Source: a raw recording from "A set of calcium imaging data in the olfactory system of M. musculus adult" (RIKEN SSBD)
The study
The collection holds in vivo two-photon GCaMP imaging of the adult mouse olfactory system (sensory neuron cell bodies, their axon terminals in olfactory bulb glomeruli, and mitral/tufted cell dendrites and cell bodies). It was made to compare activity during nasal airflow and during odors at several dilutions.

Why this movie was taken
It is one of several repeated trials on field anterior3 at different airflow rates (50, 200 and 300 are listed); this is rate 300 (probably mL/min), trial 1. It was not chosen for what it shows and may be uneventful. It films mitral/tufted cell dendrites in glomeruli of the olfactory bulb in a living mouse; GCaMP (variant not recorded) brightens when calcium rises. Both panels show the same 509 x 509 µm field, 1.99 µm per pixel. Left: fluorescence in gray, fixed contrast. Right: dF/F against the mean of 0-9 s, blurred by 4 µm (black no change, red +30%, yellow +80%, white +150% or more, blue -25%, cyan -50%). 104 frames, 0.429 s apart, 3-frame running mean, 0.0 to 44.2 s of a 45 s recording. Airflow times are not recorded; onset near 13 s is only inferred from other sampled trials of the series, and the end is unknown. No motion or bleaching correction; detector offset not subtracted. Single sniffs cannot be resolved, and fast flicker or banding may be aliasing.

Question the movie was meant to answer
Does calcium signal in the mitral/tufted dendrites change during nasal airflow at this rate, and if so where, when and in which direction?

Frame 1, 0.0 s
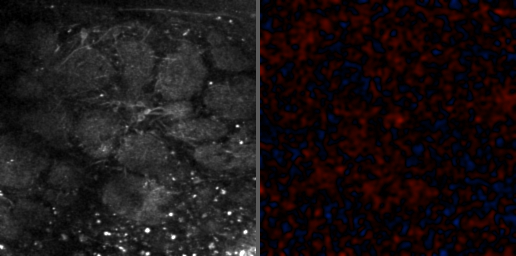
Mitral and tufted cells, the output neurons of the olfactory bulb, send apical dendrites into glomeruli, and here GCaMP fills those tufts so that about a dozen and a half rounded glomeruli, most roughly 70-110 µm across, stand out from darker surroundings. Brighter processes run between them and converge on some tufts; one small body with branching processes beside a glomerulus is probably a superficial tufted cell. The scattered bright puncta are of uncertain origin, perhaps autofluorescent.

From other work, each glomerulus collects axons from sensory neurons expressing one odorant receptor. Their glutamate depolarizes the tufts and calcium enters, while periglomerular and short-axon cells provide inhibition. Many sensory neurons also respond to mechanical force, so airflow alone can drive glomeruli, and inhibition could make others fall. This trial asks which of these happens at rate 300.

The dendrites are now in their resting state, presumably before airflow. Resting calcium and indicator level give the tufts a dim, fairly even glow, and dF/F is a weak patchwork of rises and falls that mostly ignores glomerular borders. The slight positive bias over a few tufts could be spontaneous or respiration-linked activity, noise, or early bleaching, since this frame belongs to its own baseline.

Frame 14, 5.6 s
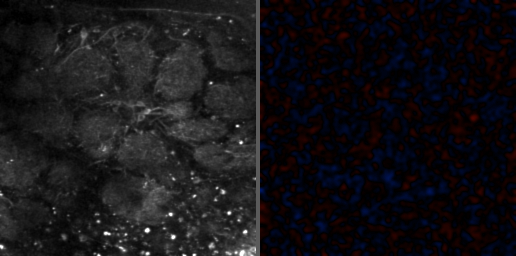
The mitral and tufted cell dendrites stay at rest, with no glomerulus showing a sustained calcium rise or fall. The weak positive bias of the first second fades by about 1.7 s, and dF/F then hovers around zero or slightly below, in small patches that shift from moment to moment without keeping to glomerular borders.

The early excess was spread across much of the field, not confined to a few tufts. This makes receptor-specific input an unlikely cause and favours a shared one, such as fast initial bleaching or settling at scan start, though a brief, widespread drop in spontaneous or breathing-linked activity remains possible.

The tufts keep their dim glow and the superficial processes their shape, so the tissue is stable enough to compare later frames with this baseline. Any ongoing synaptic drive is probably too weak, or too fast at this frame rate, to leave a lasting calcium signal.

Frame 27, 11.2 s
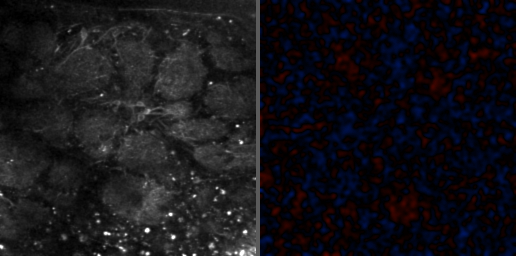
The mitral and tufted cell dendrites stay near resting calcium, with no field-wide rise or sustained fall. Most of the small positive and negative dF/F patches still come and go without keeping to glomerular borders, although an edge glomerulus rises by about 4% for a moment near 8 s.

From 10.7 s a weak rise about 50-60 µm across sits over the bright tuft beside the puncta-rich region, and at 11.2 s a smaller one appears over part of a large upper-row glomerulus. Each averages only about +4-5%, little more than the resting scatter, and has lasted no more than two frames, so they do not count as a response.

If real, they probably reflect brief spontaneous or breathing-linked input to particular tufts, because they precede the inferred airflow onset near 13 s; that onset is uncertain, so an earlier start is possible. Noise could also produce them. The thin paired rise and fall along one glomerulus edge more likely reflects slight tissue movement than dendritic calcium.

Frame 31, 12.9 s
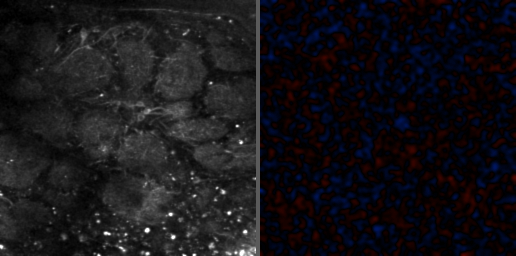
The mitral and tufted cell dendrites remain near resting calcium up to the inferred airflow onset, with only weak, brief fluctuations in single glomeruli. The rise over the bright tuft beside the puncta-rich region is still there at 11.6 s, shrinks by 12.0 s and is gone by 12.9 s, and the smaller rise over the upper-row glomerulus also breaks up. As they fade, the edge glomerulus that rose briefly near 8 s brightens faintly again at 12.0-12.4 s and is back in the background at 12.9 s.

Because these patches roughly fit individual glomeruli and rise at different times, they may be spontaneous or breathing-linked bursts of input to separate tufts. The evidence is thin: they average only about +3-5%, and the three-frame averaging can stretch one noisy frame to about a second. A faint fall at a border between two central glomeruli is equally brief, so it does not demonstrate inhibition. No airflow response is visible yet.

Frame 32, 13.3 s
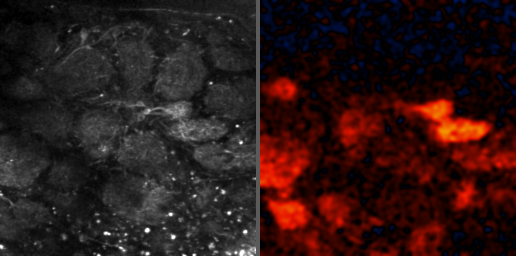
Mitral and tufted cell dendrites in a subset of glomeruli now take up calcium abruptly, the first clear response of the trial and in line with the inferred airflow onset. Two adjacent tufts beside the central processes rise most, to about +45% on average. Three glomeruli at the opposite edge follow at roughly +25-35%, with weaker rises in several others, while the large tufts of the upper row stay at baseline. The tuft that flickered around 11 s barely takes part, so that flicker did not foreshadow this response.

The rises fill whole glomeruli and the tissue has not shifted, which points to synaptic drive rather than movement. Probably airflow excites some receptor-defined sensory axons, mechanically or through trace odor, and their glutamate depolarizes these tufts. Signal also extends into the process entering the smaller strong tuft, perhaps calcium carried by dendritic spikes. The upper row's silence need not mean weak input: every tuft in the top third is flat, as expected if those lines were scanned before the airflow began. Frame averaging understates the first step. The faint negative patches above are no larger than baseline flicker, so inhibition is not shown.

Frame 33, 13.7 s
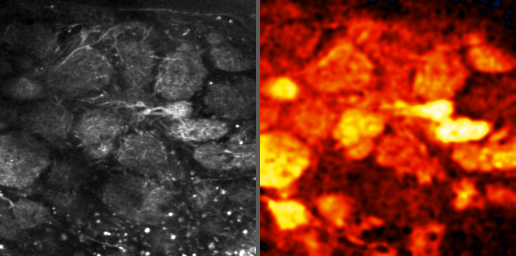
Calcium entry becomes much larger and recruits most of the visible tufts within one frame step. The two adjacent leading tufts climb from about +45% to about +120%, and the process feeding the smaller one brightens with them. The early glomeruli at the opposite edge and the lobed central one reach roughly +70-90%. Large upper-row tufts, at baseline at 13.3 s, now show about +30-45%, whereas a glomerulus at the field edge above the leading pair and the large lower central one respond weakly.

The same tufts still lead, so this looks like graded excitation: broad airflow-driven sensory input, probably strengthened by glutamate-driven depolarization and dendritic spikes, with strength differing by receptor identity. The upper row's apparent lag may largely be line-by-line scanning if onset fell mid-frame, so its baseline level at 13.3 s should not be read as lack of response. The weaker rise between glomeruli may come from other dendrites or out-of-focus light. No inhibition is evident.

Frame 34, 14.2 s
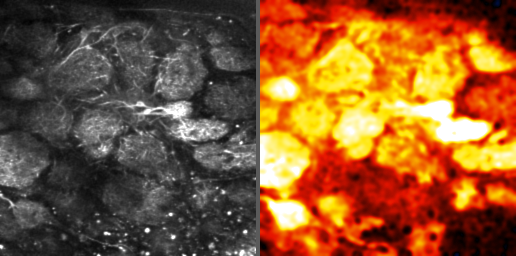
Calcium keeps rising in almost every visible mitral/tufted tuft, and the ranking among glomeruli is largely preserved. The leading pair passes +150%, where the scale saturates and hides its true peak, and the process entering the smaller tuft rises with it. Glomeruli near the opposite edge and the lobed central one reach roughly +125-145%, and the large upper-row tufts about double to +60-85%. The edge glomerulus above the leading pair now responds modestly, around +40%, so it is weakly driven rather than silent; the large lower central one also stays weak.

This proportional growth fits one shared airflow drive, scaled by each glomerulus's sensory input and local inhibition. Much of the apparent climb is probably the three-frame average filling in after a faster onset, plus indicator kinetics. Several bright puncta, including one beside the leading pair, stay dark in dF/F, supporting autofluorescence or inactive material. No tuft falls below baseline, though weak responses could still conceal inhibition.

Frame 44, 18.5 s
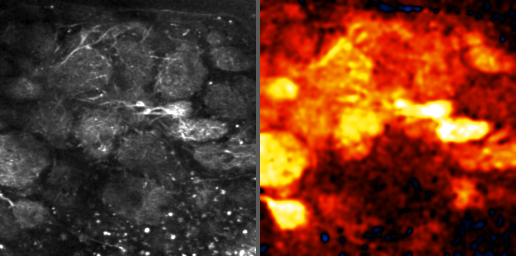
The mitral/tufted tufts reach their calcium peak near 14.6 s, about 1.3 s after the first rise, then separate into fast-declining and sustained responders. The glomerulus between the lobed central one and the leading pair had reached about +80%, yet falls to about +10% by 17.2 s. The lobed one, at or above +150% at peak, still holds about +85%. The leading pair stays strongest but also declines, with the larger tuft dropping below the scale limit to about +125%. Upper-row tufts fall to roughly +30-60%. Most of the loss comes before 17.2 s, after which the opposite-edge glomeruli and some others regain a little before 18.5 s.

Because neighbouring tufts decay so differently, indicator kinetics alone are unlikely to explain this, and the earlier picture of one proportionally scaled drive fits only the rise. Unequal adaptation of sensory input is a likely cause: during odors, glutamate input and mitral/tufted calcium share such dynamics, and GABAergic inhibition of the axon terminals probably sets gain more than time course (PMC8059884). Sustained calcium suggests airflow continues, but its end is unknown. Tiny negative patches recur near the large lower central glomerulus, too weak to separate inhibition from bleaching.

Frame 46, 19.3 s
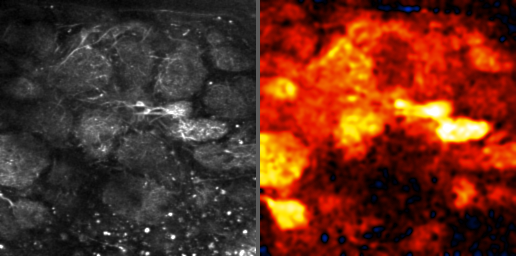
The mitral and tufted cell tufts keep losing calcium, now together across much of the field, and no new glomerulus is recruited. The lobed central glomerulus slips from about +85% to +75%, the small glomerulus at the opposite edge falls from about +115% to +95%, and the middle upper-row glomerulus drops furthest toward baseline, to roughly +15-20%. The leading pair declines too, to about +110-120%, and little of either tuft now reaches the scale limit.

The fall is stepwise in the same direction over both frames and spans tufts and the weaker signal between them, so a shared loss of drive probably adds to glomerulus-specific decay. Sensory adaptation, a slow breathing-linked dip or weakening airflow could each cause it. A full airflow stop seems less likely, since the strong tufts remain far above baseline, but slow indicator decay leaves that open. The dark patches around the lower central glomerulus stay scattered, so they do not demonstrate inhibition.

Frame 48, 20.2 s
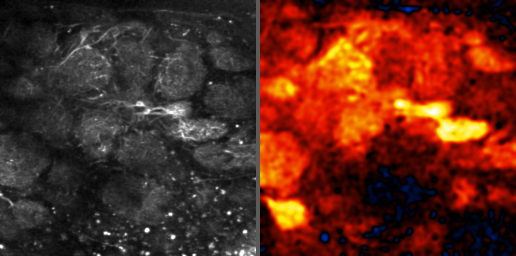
Calcium now falls unevenly. The lobed central glomerulus drops from about +75% to +50% and the large glomerulus at the opposite edge from about +70% to +45%, while its small neighbour loses much less and the leading pair slips to about +90%. The large upper-row tuft nearest the branching processes regains a little, to about +55%, and the middle one holds near +20%. This weakens the earlier idea of a field-wide loss of drive and argues against a simple airflow stop. Glomerulus-specific adaptation may be acting, but the split between upper and lower field could also be breathing or sniffing aliased by line scanning.

Over the large lower central glomerulus, small negative specks have increased, but together they average only about -1%, within its resting fluctuation. Its weak airflow response has simply run down to baseline. Lateral inhibition through short-axon and periglomerular cells could help suppress these weakly driven tufts, but the nearby puncta-rich region also returns to near zero, so nothing here requires it.

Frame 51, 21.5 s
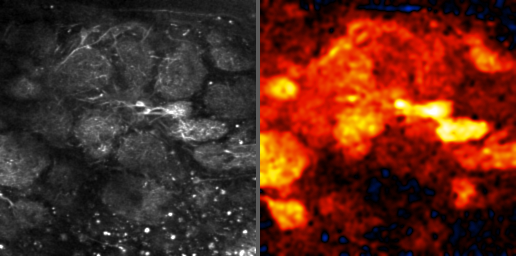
The mitral/tufted tufts exchange strength rather than continuing to decline. The lobed central glomerulus regains calcium, from about +50% to +65%, and the large glomerulus at the opposite edge recovers similarly. The leading pair and the edge glomerulus below it also rise by about 10 points. Meanwhile the large upper-row tuft nearest the branching processes slips to about +42%, and the small neighbour of the recovering edge glomerulus weakens.

Steady adaptation should not rebound this way. Tufts at similar scan heights mostly change together: the middle of the field gains while the top and the lower edge glomerulus lose, about 3 s after the previous small crest near 18 s. That favours breathing- or sniff-modulated input aliased by line-by-line scanning, although real differences in drive or inhibition between glomeruli remain possible. Continuing modulation of this kind suggests the drive is still present.

The negative specks over the large lower central glomerulus become fewer and its average is slightly above baseline, so no case for lateral inhibition can be made there.

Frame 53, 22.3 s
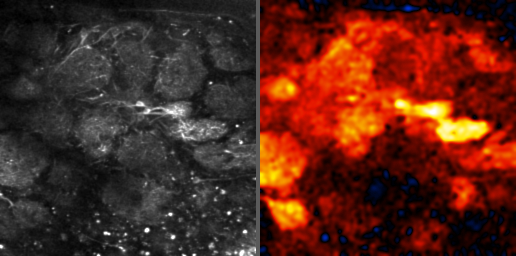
The mitral/tufted tufts swap strength again, partly undoing the previous rebound. The lobed central glomerulus falls back from about +65% to +55%, and the large glomerulus at the opposite edge also loses about 10 points, in steps across both frames. The large upper-row tuft nearest the branching processes, which had declined earlier, now holds near +40%. Such back-and-forth around a raised level fits continuing drive with slow modulation better than steady adaptation.

The crest runs down the field, reaching the upper row near 20-21 s and the middle near 21.5-22 s. A true slow rhythm, scanned from the top, would appear slightly earlier in lower tufts, not later by about a second, whereas a breathing or sniff rhythm near 2 Hz sampled too slowly would drift downward like this. The small upper glomerulus on the leading pair's side peaks later than the large upper-row tuft at similar scan height, so real differences in the timing of input between glomeruli probably add to it.

The leading pair changes little and stays near +90-100%. The specks over the large lower central glomerulus do not lower its average below baseline.

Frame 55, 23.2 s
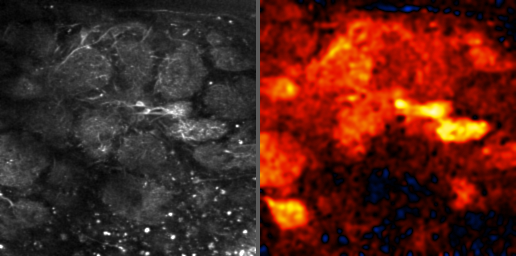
The mitral/tufted tufts in the middle of the field keep losing calcium, while the upper row holds. The large glomerulus at the opposite edge drops from about +50% to +40%, the lobed central one slips to about +40%, and the edge glomerulus below the leading pair weakens to about +25%. The leading pair also declines in both frames, to about +75% on average. The middle upper-row tuft gains slightly, and the small neighbour of the large edge glomerulus changes little.

This repeats the split seen at 20.2 s, about 3 s later and after an intervening rebound. The recurrence strengthens the case for a faster breathing or sniff rhythm aliased by line scanning, on top of slow adaptation or inhibition that lowers the strongest tufts. Drive probably continues.

The large lower central glomerulus stays at baseline with only scattered negative specks, so inhibition remains unproven.

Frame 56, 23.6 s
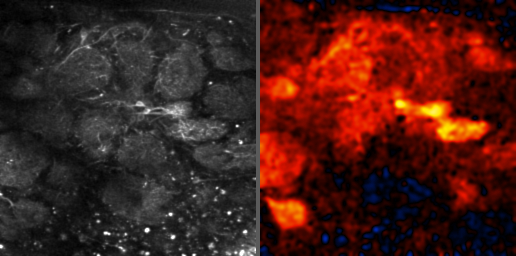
Calcium now falls in nearly all the responding mitral/tufted tufts at once, including the upper row that held at 23.2 s. The large upper-row tuft and the process along its edge lose roughly 10 points, the lobed central glomerulus slips from about +40% to +30%, and the small and large glomeruli at the opposite edge dim too. The leading pair loses most in absolute terms, from about +75% to +55-60%, and remains the strongest.

The alternating split between upper and lower field is absent here, so aliased breathing alone explains this step less well. A shared drop in sensory drive is more likely, perhaps weakening or ending airflow, with residual signal outlasting input as calcium clears and GCaMP decays. One averaged step cannot separate this from another slow dip, which would rebound.

Negative specks over the large lower central glomerulus increase as the weak excitation around them wanes, but its average is only about -1%. Lingering inhibition could contribute, yet the puncta-rich region darkens too, so a slight drop in baseline from bleaching or drift is as plausible.

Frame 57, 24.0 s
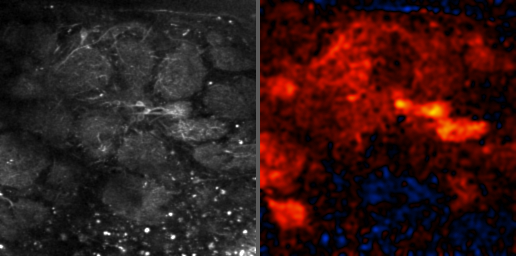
The mitral/tufted tufts lose calcium together again, by about as much as in the previous step and without a rebound. The lobed central glomerulus drops from about +30% to +15%, and the large upper-row tuft falls to about +20%. The glomeruli at the opposite edge dim to about +20-30%, while the leading pair and the process entering it slip to about +30-45%.

Two consecutive shared drops, in upper and lower field alike, strengthen the case that sensory drive is weakening or has stopped. Calcium is then probably being pumped out of the dendrites, with GCaMP lagging. The strongest tufts would stay visible longest simply because they started highest, but a deeper slow dip is still possible.

The large lower central glomerulus now averages about -3%, its first dip clearly beyond resting fluctuation, and the dip spreads past its border. Fading excitation could be unmasking bleaching or drift, so this spread does not favour glomerulus-specific inhibition.

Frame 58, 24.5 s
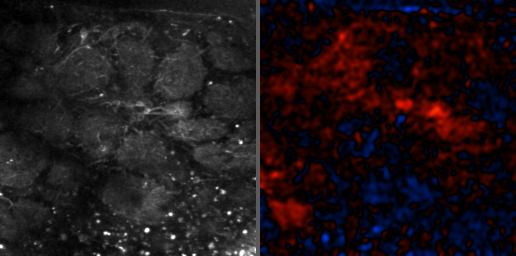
The mitral/tufted tufts lose calcium for a third step in a row, nearly as large as the two before. The leading pair and the process entering it drop to about +10-20%, and the large glomerulus at the opposite edge falls close to baseline while its lower neighbour keeps about +15%. Three similar steps are what the three-frame average would make of a single abrupt fall, so airflow-driven input has probably stopped, about 10 s after onset.

The lobed central glomerulus, once among the strongest, now sits at or slightly below baseline in patches, while the weaker large upper-row tuft keeps about +10%. Starting height alone therefore does not set the order of decay, as my last note implied. Faster clearance or lingering suppression could contribute.

Weak negative patches, about -2 to -3%, also appear over the middle upper-row tuft and the edge glomerulus above the leading pair, while the lower central dip does not deepen. Gradual bleaching should not appear in step with the collapse, so brief post-stimulus suppression is possible, though values this small could also reflect a slight baseline loss uncovered as excitation ends.

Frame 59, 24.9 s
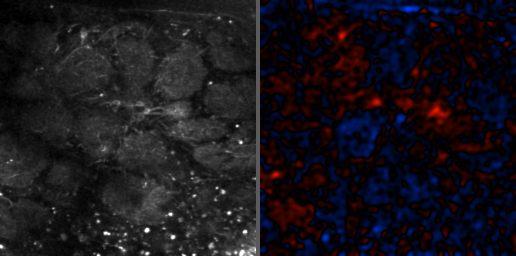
The mitral/tufted tufts lose most of their remaining calcium, and two glomeruli now drop below rest as units. The lobed central glomerulus, patchy at 24.5 s, becomes a nearly continuous dip averaging about -7% that fits its outline, and the middle upper-row tuft falls to about -5%. The leading pair falls again, with its larger tuft close to baseline and about +15-20% left around the entry process of the smaller one. The large upper-row tuft keeps only patchy signal, and the lower glomerulus at the opposite edge about +5-10%.

The continued fall without a rebound fits ended airflow input. Because these dips follow glomerular borders while neighbours stay near or above zero, shared bleaching explains them poorly. Post-stimulus suppression is more likely, perhaps depressed sensory terminals, lingering GABAergic inhibition or dendritic afterhyperpolarization, but the dips must outlast this step. The lower central dip stays scattered and remains ambiguous.

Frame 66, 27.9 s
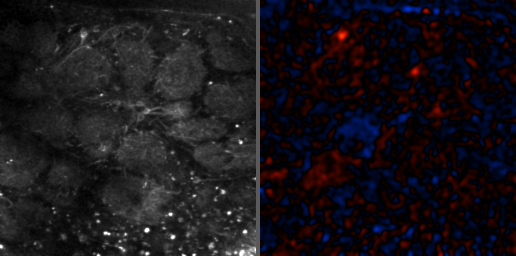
The mitral/tufted tufts have largely returned to rest, so airflow drive has very probably ended, but the lobed central glomerulus stays suppressed. Its dip fills its outline by 25.3-25.7 s and still averages about -8% at 27.9 s, outlasting frame averaging. The middle upper-row dip and the scattered negativity around the lower central glomerulus fade by about 27 s. Bleaching should not recover, so it does not explain those dips. Depressed sensory terminals, lingering GABAergic inhibition or afterhyperpolarization could leave the lobed tuft below rest. The tissue has shifted sideways by only about 0.5 µm since rest, too little to dim a whole glomerulus, though a local focus change is not excluded.

The leading pair keeps only a shrinking residue near the entry process. From 26.6 s the small glomerulus below the lobed one regains weak signal, about +7% at 27.5 s, perhaps from spontaneous input or a delayed after-effect of the stimulus. The probable superficial tufted cell body also brightens after 25.7 s, to about +40% at its centre, while the nearby upper-row tuft fades, so calcium in the cell body need not follow that tuft.

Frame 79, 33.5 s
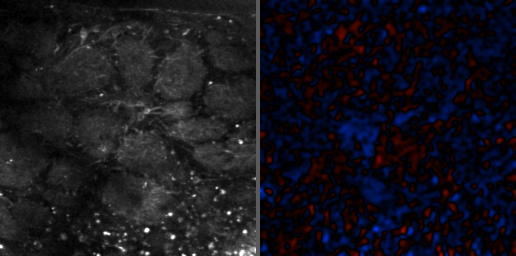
The mitral/tufted tufts mostly stay at rest, but the small glomerulus below the lobed one fires a late calcium event of its own. After a partial lapse at 28.8 s it fills its whole outline, averaging about +15% near 30.0 s and well above its first rise at 27.5 s, with a thin process beside it also brightening. It is fading by 31.8 s and nearly gone by 33.5 s. Because its neighbours do not join in, renewed airflow is unlikely. The same glomerulus also brightens by about 10-15% around 27-31 s in repeat trials, so a delayed after-effect of the airflow, perhaps release from inhibition or returning sensory input, is more likely than a chance spontaneous burst.

The lobed glomerulus remains below rest, at about -8 to -10% some 9 s after its dip began, with no clear recovery. Brief GABAergic inhibition or afterhyperpolarization would probably not last so long. Depressed sensory input or reduced ongoing activity fits better, and in odor imaging mitral/tufted suppression is usually matched by less glutamate input (PMC8059884). The fixed paired rise and fall along nearby processes fits slight lateral drift.

The weak upper-row rise at 30.9-32.6 s fades, as does most of the cell-body signal.

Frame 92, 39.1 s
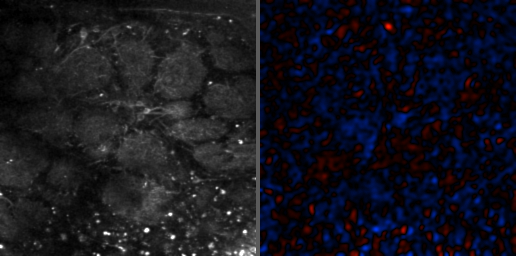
The mitral/tufted tufts stay mostly at rest, but two glomeruli far apart produce late calcium events without any field-wide drive. The small glomerulus below the lobed one, which fired near 30 s, becomes active again from about 35.2 s and reaches about +8% near 36.9 s. Over the same second the edge glomerulus above the leading pair, only modestly driven by airflow, fills its whole outline at about +7%. Both have largely fallen away by 38.2 s. Because the leading pair stays quiet, renewed airflow is unlikely; spontaneous or breathing-linked sensory input, perhaps amplified within each glomerulus, fits better. The repeat in the same small glomerulus suggests it remains unusually excitable after the stimulus.

The probable superficial tufted cell body brightens again at 35.2-36.0 s, then fades. A separate small spot above the middle upper-row tuft, rising since about 31 s, stays bright from 36.0 s, either calcium in a small cell or process or something drifting into focus.

The lobed glomerulus's dip stays near -7 to -8%, about 14 s after it began. Its persistence suits reduced ongoing input. The tissue has drifted sideways by about 0.6 µm, enough to explain the paired rise and fall along the processes but not a dip filling a glomerulus.

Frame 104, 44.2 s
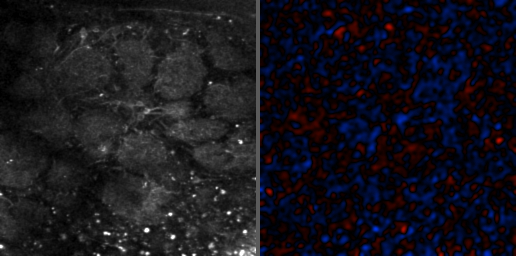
The mitral/tufted tufts end the trial near rest, apart from a last, very weak calcium event. At 42.9-43.8 s the edge glomerulus below the leading pair rises by about 4%, clear of its resting scatter, while the one above the pair, active near 37 s, shows only about +3%, which noise could produce. Both fade by 44.2 s. The leading pair stays quiet, so spontaneous or breathing-linked input again fits better than renewed airflow.

The lobed glomerulus still averages about -6% almost 20 s after its dip began, so recovery is slight. The fixed paired rise and fall along the nearby processes reflects slow lateral drift, which does not account for a whole-glomerulus dip. The small upper spot stays bright for about 8 s, which suits drift into focus better than a brief calcium event.

Over the whole trial, calcium rose at 13.3-13.7 s in most tufts, peaked near 14.6 s and collapsed by about 25 s. Broad, graded excitation is clear; suppression is suggested only afterwards, chiefly in the lobed glomerulus.

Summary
Mitral and tufted cells send apical dendrites into glomeruli, where sensory axons excite them with glutamate and local GABAergic cells restrain them. GCaMP reports the resulting calcium. The tufts rested until about 12.9 s, with only weak fluctuations of about 4-5%. At 13.3 s calcium rose in a subset of glomeruli, led by two adjacent tufts beside the central processes. By 13.7 s most visible tufts had joined; the upper row's apparent lag is largely explained by line scanning. The response peaked near 14.6 s, above +150% in the leading pair. Tufts then diverged: one central glomerulus was down to about +10% by 17.2 s, while others stayed raised and fluctuated with a period of about 3 s, probably a faster breathing or sniff rhythm near 2 Hz seen through slow scanning. From 23.6 s calcium fell in nearly all responding tufts in three similar steps, as frame averaging would render one abrupt fall, so airflow probably ended about 10 s after it began. Most tufts were near rest by 25 s. The lobed central glomerulus dipped 7-10% below rest from 24.9 s and was still about 6% low at 44.2 s. A few glomeruli produced weak late events.

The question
Yes, calcium clearly rises during the inferred airflow. The increase starts at 13.3 s, is widespread by 13.7 s, peaks near 14.6 s and collapses between 23.6 and about 25 s. It is strongest in the leading pair, strong in the lobed glomerulus and those at the opposite edge, moderate in the upper row, and weak in the large lower central glomerulus. No convincing decrease accompanies the rise: the lower central glomerulus only returns to baseline during the response, and the lobed dip comes afterwards. Airflow times are not recorded, and one trial at one rate cannot separate airflow from trace odor or show rate dependence.

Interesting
1. Neighbouring tufts kept different time courses: the glomerulus beside the lobed one lost most of its response by 17.2 s, while the leading pair stayed strong. Receptor-specific adaptation of input is a likely cause, since glutamate dynamics explain much mitral/tufted diversity during odors (PMC8059884); unequal inhibition is possible. The difference is clear, its cause unknown. Axon-terminal or glutamate imaging with local GABA receptor block would test it.

2. The lobed glomerulus responded strongly, then fell below rest and barely recovered. It does the same in the repeat trials at this rate and at rate 200, and at rate 50 it dips as soon as its shorter response ends, so the dip follows the response rather than bleaching or the measured drift of about 0.6 µm. Depressed sensory input could lower its ongoing activity. Confidence is fairly high that it is real, low on cause. Glutamate imaging would help.

3. After the collapse, the small glomerulus below the lobed one brightened near 27.5, 30.0 and 36.9 s, by up to about 15%, while the leading pair stayed quiet. Repeat trials show a similar rise around 27-31 s, which favours a delayed after-effect of airflow over chance activity. Edge glomeruli showed weaker events near 37 and 43 s, the last close to noise. Faster imaging with respiration recording and varied airflow duration would test this.

